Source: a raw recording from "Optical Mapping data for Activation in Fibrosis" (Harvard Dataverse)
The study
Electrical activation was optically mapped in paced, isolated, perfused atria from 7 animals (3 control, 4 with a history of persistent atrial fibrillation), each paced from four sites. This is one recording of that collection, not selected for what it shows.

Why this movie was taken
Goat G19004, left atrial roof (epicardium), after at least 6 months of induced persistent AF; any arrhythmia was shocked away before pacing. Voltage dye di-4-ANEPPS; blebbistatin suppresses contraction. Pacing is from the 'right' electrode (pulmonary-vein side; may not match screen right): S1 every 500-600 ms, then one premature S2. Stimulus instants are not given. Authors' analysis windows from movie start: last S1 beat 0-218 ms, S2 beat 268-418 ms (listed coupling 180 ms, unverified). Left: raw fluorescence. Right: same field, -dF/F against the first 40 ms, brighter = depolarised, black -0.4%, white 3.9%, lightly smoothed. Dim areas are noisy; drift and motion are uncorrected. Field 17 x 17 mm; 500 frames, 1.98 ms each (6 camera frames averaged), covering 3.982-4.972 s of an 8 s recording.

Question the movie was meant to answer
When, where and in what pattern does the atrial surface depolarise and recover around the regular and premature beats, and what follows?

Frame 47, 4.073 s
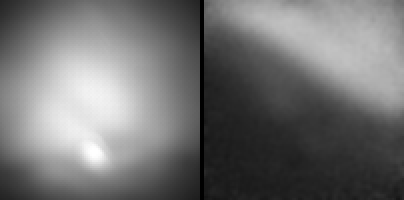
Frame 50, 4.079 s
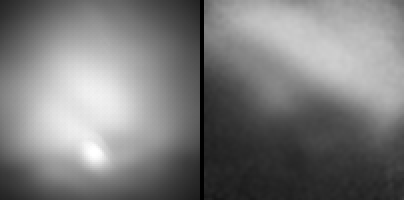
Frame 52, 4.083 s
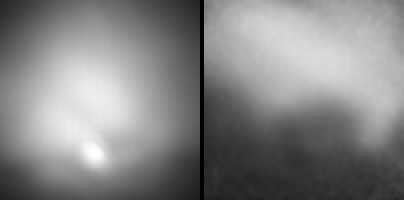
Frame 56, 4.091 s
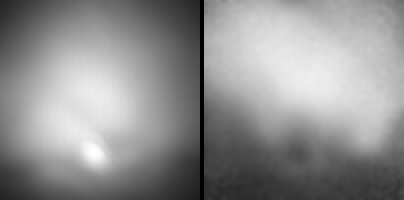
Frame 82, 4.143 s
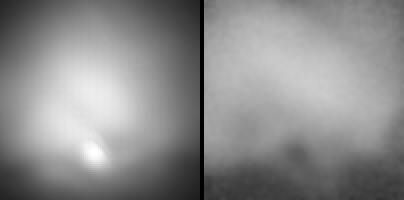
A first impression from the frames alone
Activation order beyond the line reverses: the last site in S1 becomes the first strong breakthrough in S2. Seen: in S1 the tongue and the finger fire by 4.083 s, while the bay between them fires late (4.083-4.091 s). In S2 the first strong breakthrough (4.345 s) protrudes at about the same place as that bay. The tongue site gives only a weak early rise, and the finger site lights at about 4.35 s. The third wave's interior activation (about 4.575 s) and the fifth wave's weak patch (about 4.914 s) also lie near this middle site. Inference: at least three parallel crossings may exist, two that are fast at long cycle length but recover slowly, and a middle one that is slow but more dependable when early. This resembles the fast/slow pathway trade-off known from dual AV-nodal physiology. Alternatively, the middle is simply where the creeping front is nearest, and it wins once the faster routes fail.

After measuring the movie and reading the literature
Premature beat crosses a slow line elsewhere first
In the one regular and premature beat pair recorded here, from a goat atrium with a history of long-lasting fibrillation, the regular beat crossed a slow-conduction line a few milliseconds earlier at two side sites than between them, whereas the premature beat first made a faint failed response at one side site and then broke through in between.

Limits first: the excerpt holds one S1 and one S2, so the reversal is 1 of 1 pair. The tests that would establish separate routes (repeat S1 beats, a scan of S2 intervals, endocardial mapping, histology) cannot be run. The surface recovery test came out against slow-recovering side sites.

Atrial tissue that has fibrillated for months conducts poorly across some lines. Here both beats enter from the upper right and creep to the same oblique line. What differs is where they get across.

In S1 the left 'tongue' reaches half-rise at frame 50.2, the right 'finger' at 51.0 and the bay between them at 52.3-53.0: later by 3-6 ms, though the lower strip and lower left corner are later still. In S2 the upper bay fires at 182.7, before the finger (186.2) and tongue (186.9). The order is unchanged across four thresholds, two ROI sizes and unfiltered raw fluorescence, so smoothing did not create it. Motion is negligible. Six-frame averaging does limit the S1 lead to 1.5-3 frames, and one surface signal mixes depths.

The reader's 'weak early rise' is real. A patch at the S1 tongue rises at frames 156-167, about 42 ms before the middle's half-rise, to ~9% of the S1 amplitude, then stays level without spreading; 0 of 133 other positions match it. So the tongue still responds first in S2 but does not take over the surface. Passive spread and a deeper active layer cannot be told apart.

Meanwhile the front nearly stalls, then jumps where the middle adjoins it; the lower tongue follows. That near-continuity partly meets the reader's refuting condition. Failure of the quick route plus a source-sink contest at a fixed line explains this without parallel pathways, but is inferred.

The AV-node-like reading is weak. Side sites recover slightly earlier at the surface, not later. Among six waves the middle is first in two, the finger in three, the tongue in one; middle and finger each fire in five, and the sixth is truncated.

None of four testable movies shows the switch: three keep their order and one changes its entry. They may lack such a line, so this is weak evidence.

The nearest opened paper is the source, PMC8496790: premature beats enlarge slow regions and, with bottom pacing, create a 45-degree block line. Human mapping likewise reports more block and layer asynchrony. New is only this order reversal with a failed first response, in one beat pair.

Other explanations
1. Subsurface layer activated through the tongue, surface detached, in S2 (about 25%). For: the patch is faint and holds level while the surface is quiet; the third wave fires the tongue/left side first. Against: passive spread would look similar; no endocardial map. Compatible with the best explanation.

2. Discrete parallel pathways, side ones fast but slow-recovering, a slow dependable middle one, as in the AV node (about 10%). For: the switch; focal sites recur. Against: side surface recovers no later; middle first in only 2 of 6 waves, finger in 3 of 6; each fires in 5 of 6. A hidden connection's recovery is untested.

3. Different incoming wave at S2 (about 7%). For: right-edge interval ~214 ms against a listed 180 ms; the source excluded one animal's right pacing for a spontaneous beat. Against: same early corner, (81,21) and (84,20), same line and slope.

4. Blur, smoothing, motion or drift (about 3%). For: the S1 lead is 1.5-3 frames and S2 rides on S1 repolarisation. Against: the order survives in raw fluorescence, four thresholds and two ROI sizes; shifts <=0.22 px.

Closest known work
Nearest opened: PMC8496790 (source). Same: preparation, probable dataset, premature beats extending block lines and changing the activation pattern. Left as new: only the S1-S2 order reversal of sites along one line, and the faint early patch at the S1-first site, in one beat pair.

PMC7074567 (opened, passages): spontaneous early beats in human right atrium increase block and endo-epicardial asynchrony. Differs: electrodes, no switch of crossing site along one line in the passages read.

PMC9390318 (opened, passages): programmed extrasystoles increase block and asynchrony; discusses unidirectional block and source-sink mismatch. Differs likewise.

PMC4533242, PMC5874259 (abstracts only, not opened): source-sink block of premature waves at thickness changes in infarct border zone; ventricle.

PMC7047215 (abstract only): model of epicardial fibrosis, dissociation and breakthroughs.

PMC4729779 (Angel 2015): tried, not available; known only through the source paper's summary.

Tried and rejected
Later surface recovery of side sites: not found; opposite by ~6-10 frames. A most dependable middle: not found (2 of 6 first). Smoothing or ROI choice as cause: rejected. Chance patch: 0 of 133 other positions. Motion: rejected. Switch in other movies: 0 of 4. Not usable: a check failed on an import; automatic front tracking in a check hit the field edge for distal positions; third-wave late tongue time (294.6) because that site had fired at 254; bay/tongue values where the rise is ~0 (fifth and sixth waves). My first draft said the finger alone fires in the sixth wave; a late weak tongue rise (~f496) corrects that.

